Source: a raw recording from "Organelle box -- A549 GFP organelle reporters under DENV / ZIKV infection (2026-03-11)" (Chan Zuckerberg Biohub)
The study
Live A549 human lung adenocarcinoma cells, each well carrying one GFP-tagged organelle marker, were imaged in 3D on a spinning-disk confocal under Dengue virus infection, Zika virus infection or no infection (two control wells). It is a general collection; this field was not chosen for what it shows.

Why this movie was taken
It is one of 9 fields from the Dengue well C5 with this marker; fields may overlap and are not independent replicates. Left: GFP-tagged EDC4, a P-body marker, as a maximum projection that may miss part of the cells' depth (gamma 0.7, reduced in size, fixed contrast; brightest parts can saturate). Right: label-free phase of the same field, one plane. There are only 4 frames, at 0, 6, 12 and 18 h after the first; filming began a few hours after virus was added, exact delay and dose not given. Scale 0.353 µm per pixel. No channel reports which cells are infected. Cells can move, divide or detach unseen between frames. Bleaching, drift and focus are uncorrected.

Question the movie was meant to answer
In a well given Dengue virus, do the EDC4-GFP signal and its distribution, or the cells' number and shape, change over 18 h, and how does this compare with the uninfected and Zika fields?

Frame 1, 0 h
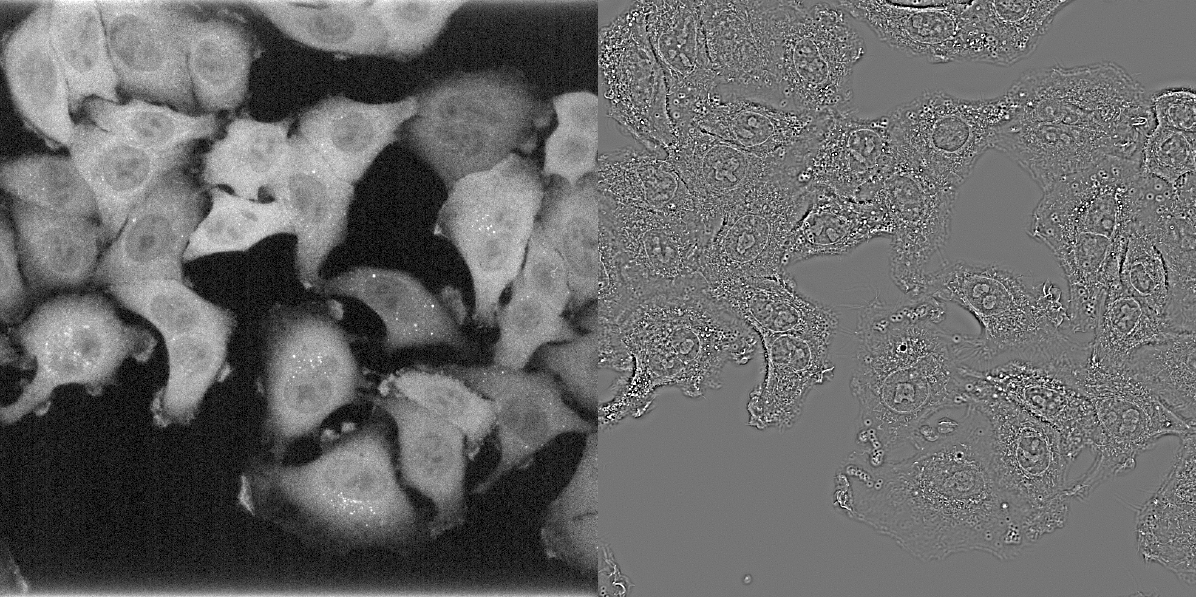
These A549 lung epithelial cells carry GFP on EDC4, a scaffold that helps couple the decapping enzyme DCP2 to its activator DCP1, which bind each other only weakly in human cells (PMC9987799). P-bodies are condensates of repressed mRNA and decay factors; most of their proteins exchange with a cytosolic pool, and they tend to dissolve when mRNA supply falls (PMC3534667). Dengue, a positive-strand RNA virus, translates and replicates its genome at the ER. Its subgenomic RNA can stall the exonuclease XRN1 (PMC10747610), and Dengue and West Nile infection have both been reported to reduce P-bodies (PMC4974515), so the experiment asks whether this balance shifts.

At this point most EDC4 is diffuse through the cytoplasm, with nuclei somewhat dimmer and nucleoli dimmer still; the projection adds cytoplasm above and below each nucleus. Bright foci are conspicuous in only a minority of cells, gathered beside the nucleus in several of them. These are probably P-bodies, though tight juxtanuclear clusters could also include autofluorescent lysosomes. Diffuse signal differs between neighbours, probably reflecting expression level and cell thickness.

The cells form spread, subconfluent islands with thin lamellae and ruffled free edges, and show no widespread rounding or detachment. Infection is already hours old but unmarked, so this is not a pre-infection baseline, and foci cannot be attributed to virus.

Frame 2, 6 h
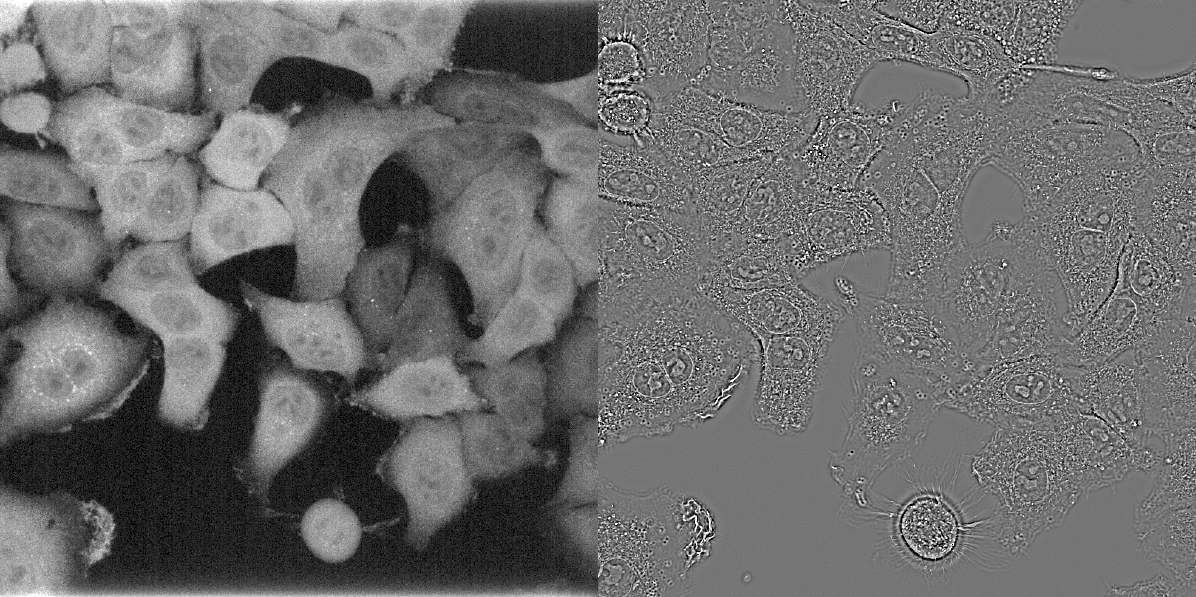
The A549 cells are still migrating, respreading and entering division, with no sign of widespread Dengue-induced damage. Islands have closed part of the open space between them, and a ruffling cell that had barely reached the field has crawled into formerly empty ground. At the free edge of the lower island, the broad cell that carried the brightest cluster of EDC4 foci at 0 h has very probably rounded up: a sphere about 20 µm across, without obvious blebs, now sits within that cell's former footprint on radial retraction fibres, while its neighbours remain beside it. This fits mitosis better than death, although chromosomes are not resolved. Two small round neighbours in another island may be new daughters or other cells in division.

EDC4 is almost uniform in the rounded cell, so this cell seems to have lost its foci on rounding. In other work P-bodies disassemble before mitosis and reassemble during cytokinesis (PMC3534667), so this need not be viral. Foci also fade in spread cells, including one with two nuclei beside the central gap, yet the left-hand cell, which also has two nuclei, keeps a juxtanuclear cluster. In the spread cells EDC4 may have returned to its soluble pool, but focus or bleaching could also explain the loss. Dengue-driven dispersal remains unproven.

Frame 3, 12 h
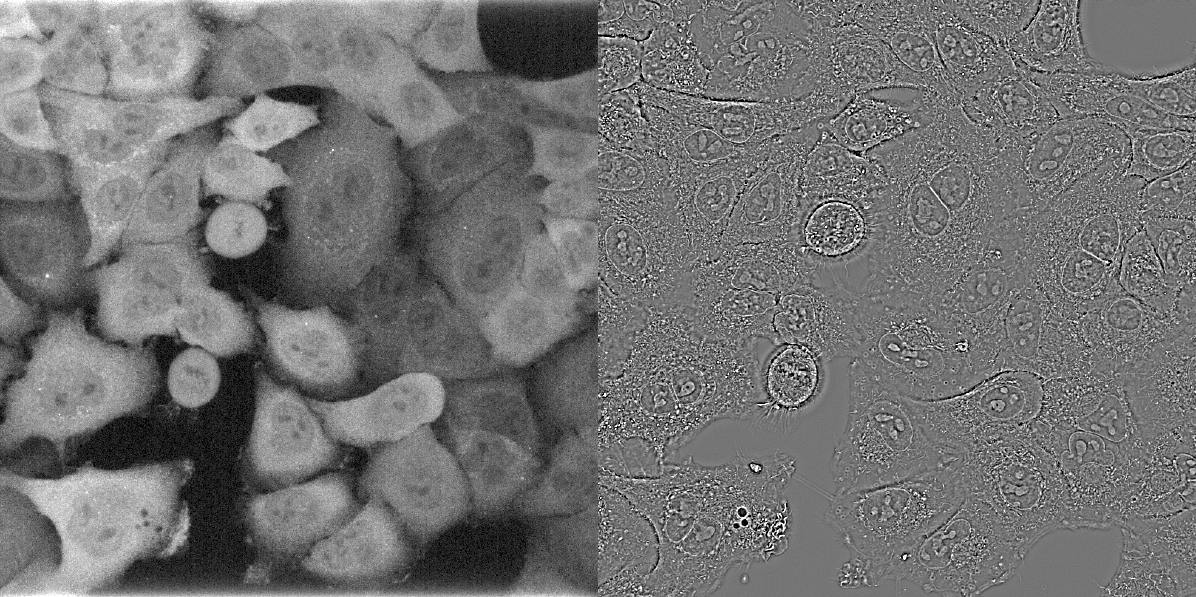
The A549 population is still dividing and filling space roughly half a day into filming, so Dengue has not imposed a visible general arrest. Two cells have rounded up, and diffuse EDC4 is excluded from a bar or irregular patch inside each. In the one beside the open gap the bar resembles a metaphase plate, firmer evidence for mitosis than the 6 h frame offered. The earlier rounded cell is gone from its place; two adjacent spread cells there are probably its daughters and show no bright foci, though the division itself went unseen.

EDC4 remains mostly diffuse, but foci now move in opposite directions in different cells. The left-hand cell, still recognisable by its paired nuclei, has lost most of its juxtanuclear cluster. Meanwhile a group of spread cells in the upper-left island, almost evenly labelled at 6 h, has gained bright granules packed around its nuclei, and fine foci surround the two nuclei of the large central cell. The new clusters could be P-bodies assembling as repressed mRNA accumulates, or lysosomes; focus may contribute to both changes. Neither direction is specifically viral, and their coexistence argues against one response shared by the whole population.

The ruffling cell, which held one or two small EDC4-excluding vacuoles at 6 h, now holds several, about 2–3 µm across, behind its ruffles. They are probably macropinosomes, though viral or stress-related vacuolation is possible.

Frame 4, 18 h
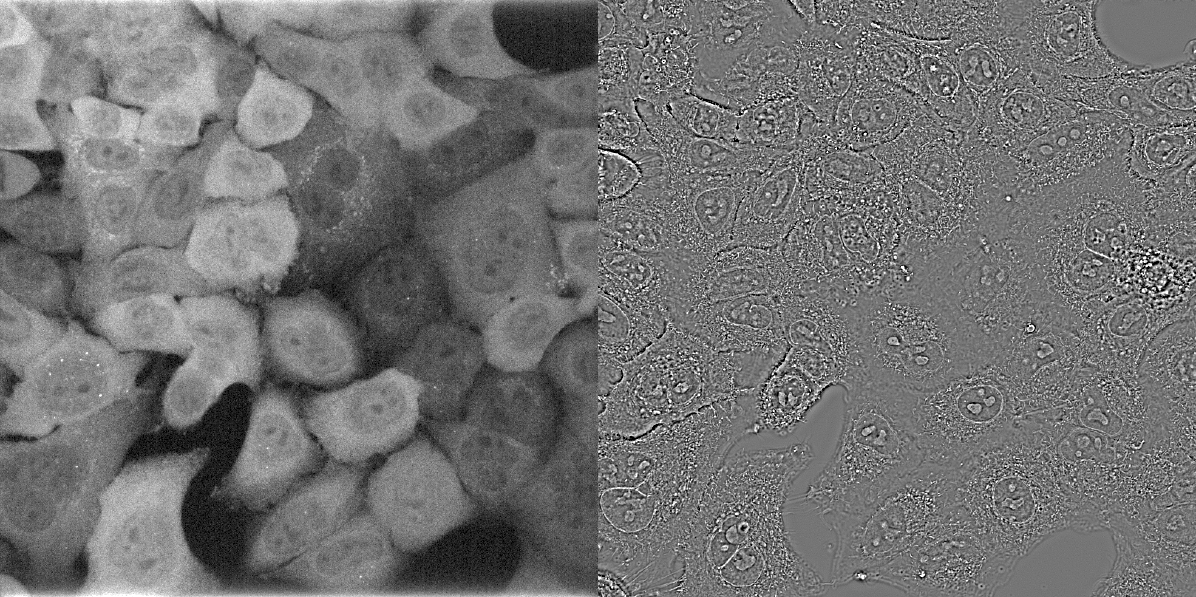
The A549 cells have kept packing together and probably completing mitosis, so the Dengue-exposed population still shows no general arrest or collapse. Both rounded cells are gone from their places. Spread cells, one apparently holding two nuclei or a closely apposed pair, now occupy one site, and smaller cells crowd the other beside the gap. These are probably their progeny, though division itself went unseen. The open space in the middle has narrowed to a channel.

EDC4 stays mainly diffuse, but the left-hand cell bordering the gap, still with its paired nuclei, now carries several crisp, separate puncta around and over them, where only faint granules were evident at 12 h. This is more typical of P-bodies. The upper-left cells also keep their perinuclear clusters, so EDC4 foci are not being uniformly dispersed, although focus may contribute to the puncta's appearance. The large, dim central cell shows coarser granules around its two nuclei; with so little EDC4-GFP, lysosomal autofluorescence is a strong alternative.

The ruffling cell's vacuoles and ruffles are no longer visible, if it is the same cell, favouring transient macropinosomes. At the right, a densely vesicular cell body with bright granules and an EDC4-free hollow lies where an ordinary spread cell was at 12 h; it is probably a dying cell or its remains. A single such cell is not evidence of widespread killing, and without infection markers no viral effect can be assigned.

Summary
EDC4 links mRNA decapping factors in P-bodies, whose assembly, in other work, follows the supply of non-translating mRNA. Dengue has been reported to reduce P-bodies (PMC4974515), but infected cells are unmarked here. At 0 h, already hours after virus was added, EDC4-GFP was mostly diffuse in spread A549 islands, with bright foci in a minority of cells. By 6 h the cell with the brightest foci had very probably rounded up on retraction fibres, its EDC4 now even, while foci had also faded in some spread cells. At 12 h two rounded cells excluded EDC4 from an internal bar or patch, probably chromosomes in mitosis. The left-hand cell's juxtanuclear cluster had largely gone, while cells in the upper-left island had gained perinuclear clusters; a ruffling cell held several vacuoles. By 18 h spread cells, probably progeny, occupied the rounded cells' places, the vacuoles were no longer evident, crisp puncta surrounded the left-hand cell's paired nuclei, and one cell had probably died. Diffuse EDC4 predominated throughout.

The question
In this Dengue field the cells became more crowded, covering about 60% of the field at 0 h and 90% at 18 h, through probable division, spreading and migration, without widespread rounding or loss. EDC4 foci changed unevenly, fading in some cells and appearing in others. That argues against complete, lasting dispersal across the field, but not against dispersal in infected cells.

The other fields examined do not separate Dengue from the rest. Coverage rose from about 55 to 76% in another Dengue field, 55 to 76% and 43 to 90% in two uninfected fields, and 47 to 64% and 45 to 60% in two Zika fields, so starting density and local migration matter. All six kept EDC4 mainly diffuse with foci in a minority of cells. Juxtanuclear foci also faded in single uninfected cells, and a large cell with two nuclei in the second Dengue field kept its foci for all 18 h. Mean EDC4 signal within cells fell by about 3 to 18% in every field, so the 13% fall here is not specific to Dengue; bleaching or thinning cells could explain it. Most foci are too faint to count reliably, so a small viral effect cannot be excluded, and one or two fields per well cannot establish a difference.

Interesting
1. The left-hand cell, identifiable by its paired nuclei, showed clustered foci at 0 and 6 h, few at 12 h and separate puncta at 18 h. P-bodies may have dissolved and reassembled. Confidence is moderate for the change and low for the cause, since focus is uncertain. Imaging 3D stacks every few minutes, with DDX6 or DCP1A co-labelled and dsRNA stained at the end, would test this and any link to infection.

2. Rounded cells at 6 and 12 h held diffuse EDC4 without bright foci, and the one at 6 h lay in the footprint of a cell rich in foci at 0 h. Its probable daughters also lacked bright foci at 12 h. This fits mitotic P-body dissolution (PMC3534667), which needs no virus; a Zika-well metaphase-like cell was also free of bright foci. Confidence is moderate. A DNA dye and frequent imaging through division would show when foci vanish and return, in infected and control wells.

3. The large, dim central cell already had two nuclei at 6 h and gained coarser perinuclear granules by 18 h. Paired nuclei also occur in other cells here and in uninfected fields, so failed cytokinesis or fusion in this line needs no viral cause. Some very dim cells in an uninfected field also carry bright granules, which could be lysosomal autofluorescence or P-bodies in weak expressers. Confidence is high for two nuclei and low for the granules' identity. Membrane and DNA labels, LysoTracker and GFP-negative controls would separate these.

